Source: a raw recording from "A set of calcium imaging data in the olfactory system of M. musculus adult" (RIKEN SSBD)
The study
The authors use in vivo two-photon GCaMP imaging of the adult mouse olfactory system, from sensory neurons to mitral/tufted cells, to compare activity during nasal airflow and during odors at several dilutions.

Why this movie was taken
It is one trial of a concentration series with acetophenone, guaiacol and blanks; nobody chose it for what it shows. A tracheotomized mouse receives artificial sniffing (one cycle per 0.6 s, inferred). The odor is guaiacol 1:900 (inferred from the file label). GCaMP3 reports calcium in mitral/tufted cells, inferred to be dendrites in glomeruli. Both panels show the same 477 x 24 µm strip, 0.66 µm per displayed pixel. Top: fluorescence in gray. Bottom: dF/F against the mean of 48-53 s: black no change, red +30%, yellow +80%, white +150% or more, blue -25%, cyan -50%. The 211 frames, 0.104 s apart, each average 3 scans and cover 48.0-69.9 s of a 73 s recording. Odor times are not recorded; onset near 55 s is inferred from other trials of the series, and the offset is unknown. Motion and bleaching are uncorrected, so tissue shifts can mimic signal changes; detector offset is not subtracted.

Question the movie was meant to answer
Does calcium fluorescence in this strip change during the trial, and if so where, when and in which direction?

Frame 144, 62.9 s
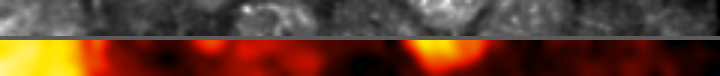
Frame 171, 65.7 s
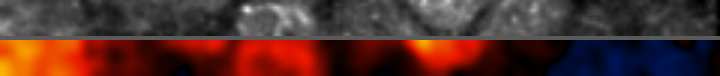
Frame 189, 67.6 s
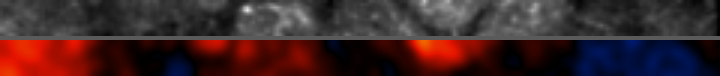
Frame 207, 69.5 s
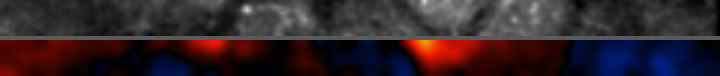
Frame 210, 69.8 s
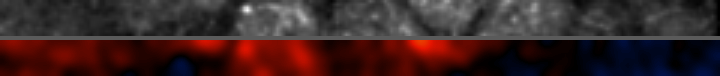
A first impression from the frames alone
The second glomerulus changes its place in the sniff cycle once odor wanes, from about 0.2 s behind the end glomerulus to nearly opposite it. Seen: during odor the second glomerulus peaks about 0.2 s after the end glomerulus. From about 63 s its smaller rises fall in the end glomerulus's troughs: about +46% at 66.4 s against 25-30% at 66.1 and 66.8 s. At 69.5 s its core is near +60% while the end, bright-rimmed and far-end tufts are all low. Established: latency in mitral/tufted cells varies between glomeruli and with odor strength. Inference: weaker drive could delay the response, inhibition recruited by other glomeruli could carve its timing, or odor desorbing from mucus could reach its receptors in another pump phase. A 0.4 s lag is long for simple concentration-dependent delay, and with a 0.6 s cycle it cannot be told from a 0.2 s lead. Pump-linked depth movement acting on a bright tuft bordered by dark gaps could also give an antiphase ripple.

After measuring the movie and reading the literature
After odor, one glomerulus flips its sniff phase
In one mouse, a single olfactory-bulb glomerulus changed the moment in the sniff at which it pulses once a smell ended, settling nearly opposite to the airflow pulses of its neighbors in all three trials (two odors) that left a fading after-response, and in neither of two trials that did not.

The cause is untested: there is no pump trace, no axon imaging in this glomerulus and no block of inhibition. What can be counted is timing, in one glomerulus of one mouse.

Mitral/tufted dendrites in this strip pulse once per artificial sniff. Before odor, the end, rim and far tufts ripple together with airflow and the second glomerulus barely ripples. The first reader saw it 0.2 s behind the end glomerulus in guaiacol 1:900 and nearly opposite it afterwards. That is correct: +0.20 s in odor, about -0.2 s (equivalently +0.4 s) in four later windows. The end glomerulus drifts, so I used each trial's pre-odor airflow ripple as clock. On it, 34 of 36 post-odor cycles in three trials lie in the half-cycle opposite to airflow excitation, against 0 of 21 during odor. The change takes one or two sniffs.

It appears in 3 of 3 trials that leave an after-response: guaiacol 1:900, guaiacol 1:300 and acetophenone 1:100. It is absent in 2 of 2 that do not: the blank (2/12 cycles) and acetophenone 1:2700 (3/12), which drives the glomerulus well but returns to baseline. A tail is not sufficient, however: end and rim tufts keep tails in guaiacol and do not flip, and the small tuft is near chance.

Graded delay fits part of it. Weaker guaiacol peaks later and the guaiacol lag creeps up late. It does not explain acetophenone 1:100, where phase stays fixed while the tail falls fourfold. Motion is unlikely, as all parts of the tuft share one phase and the neighboring tuft does not flip; haze subtraction changes nothing. Residual odor-phase ripple is excluded by negative weights. Averaging three scans lowers amplitude but cannot reverse one tuft alone.

The reading I prefer is that the after-response is lowest when air excites its neighbors, through inhibition in the bulb or because clean air rinses residual odorant (or odorant returns in the other pump phase). The waveform does not favor a dip over a bump, ripple is not proportional to tail, and these movies cannot separate bulb from nose.

Nearest opened paper: PMC13066794, on inverted post-odor patterns across glomeruli; PMC5179112 shows respiratory gating of sensory input. What is left as new is that one glomerulus changes its sniff phase at odor offset. The likely source paper (Iwata et al. 2017, inferred) could not be opened and may already plot it. Imaging sensory axons of this glomerulus, and stopping flow after odor, would decide.

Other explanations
(a) Graded concentration-dependent delay (about 15%). FOR: peaks are later at weaker guaiacol (+0.02 s at 1:300, +0.10 at 1:900); the guaiacol transition passes through +0.13 to +0.16 s; lag rises a little from 62.2-66 to 66-69.9 s in guaiacol (0.300 to 0.334 and 0.301 to 0.373 s), as delay predicts. AGAINST: in acetophenone 1:100 it does not rise (0.357, 0.348 s) while the tail falls from 1.32 to 0.32; acetophenone 1:2700, the weaker stimulus, is at most +0.06 s at its last pulse.
(b) Motion (about 5%). FOR: pump-frequency vertical shift fitted at 0.1-0.3 px in the tuft (confounded by graded signal), no reference channel. AGAINST: left, centre, right and lower parts share one phase (-0.24 to -0.29 s); right-hand field moves 0.04-0.15 px and does not flip; pre-odor and blank ripple of this tuft is 2-4% and near 0 s.
(c) Mixture of residual odor-phase and baseline ripple (under 3%): fitted odor-phase weight is negative in all three trials (-0.19, -0.48, -0.42).
(d) Out-of-focus haze: subtracting local haze leaves lags of 0.323, 0.341, 0.348 s.
(e) Averaging, excerpting or display (under 3%). Frames average 3 scans (0.104 s against a 0.6 s cycle), which lowers amplitude but cannot reverse one tuft and not its neighbors; pump harmonics do not alias onto 1.67 Hz by arithmetic. A heartbeat alias cannot be excluded by rate alone but would not lock to the pump. Gray clipping is 2-6% of tuft pixels, in odor only measured. The strip cuts the glomerulus, so only part of it is seen; one focal plane.

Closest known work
PMC13066794 (opened), nearest: mouse glomerular M/T dendrites show post-odor activity anticorrelated with the odor response, lasting seconds. Same: cell type, compartment, time after odor. Differs: inversion of the pattern across glomeruli, not of timing within the sniff. What is left as new is the timing inversion of one glomerulus.
PMC5179112 (opened): respiration gates sensory responses of mitral-layer units to phases outside respiratory firing, with net shifts across the cycle. Same: airflow-locked gating. Differs: units, light stimulation, no odor offset.
PMC7378796 (opened): mitral and tufted cells prefer different sniff phases. Differs: different cells, not one glomerulus switching.
PMC6306510 (opened): higher concentration shortens M/T latency. Differs: no post-odor inversion.
PMC8059884 (opened): glutamate onto M/T cells can return slowly after odor; M/T suppression mostly follows reduced input, which favors a peripheral or presynaptic cause here.
PMC6597857, PMC6325545, PMC9008203, PMC3610170: opened in passages; sniff-linked latency or phase, no such flip in what was read. PMC4146518: not open. Fukunaga 2012: cited in opened papers, not read.

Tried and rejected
Withdrawn: 'sharp dip' in acetophenone 1:100, a by-eye reading of a check that the skew test does not support. Withdrawn: support from the small tuft, whose cycles are 9/12, 8/12 and 7/12 in the opposite half, little above the 6/12 expected by chance. I had cut guaiacol 1:300 at 68.8 s because of a large odd event peaking at 69.7 s at +0.02 s; including it gives 11/12 and 0.335 s, so the cut does not matter. Starting at 61.6 s, in the transition, gives 12/14, 12/14, 13/14. End glomerulus as sole clock: rejected, it drifts. Phase-correlation registration failed on an argument error, replaced by linearised shift fits. Clock frequency 1.655-1.678 Hz changes the lag by under 0.01 s. Inhibition from the end glomerulus as general cause: rejected, since acetophenone 1:100 flips with the end glomerulus at its baseline airflow ripple. The rim tuft's late rise in acetophenone 1:2700 (mean 0.83, four cycles at 0.20, 0.51, 0.40, 0.36 s) is too short and scattered to count either way.

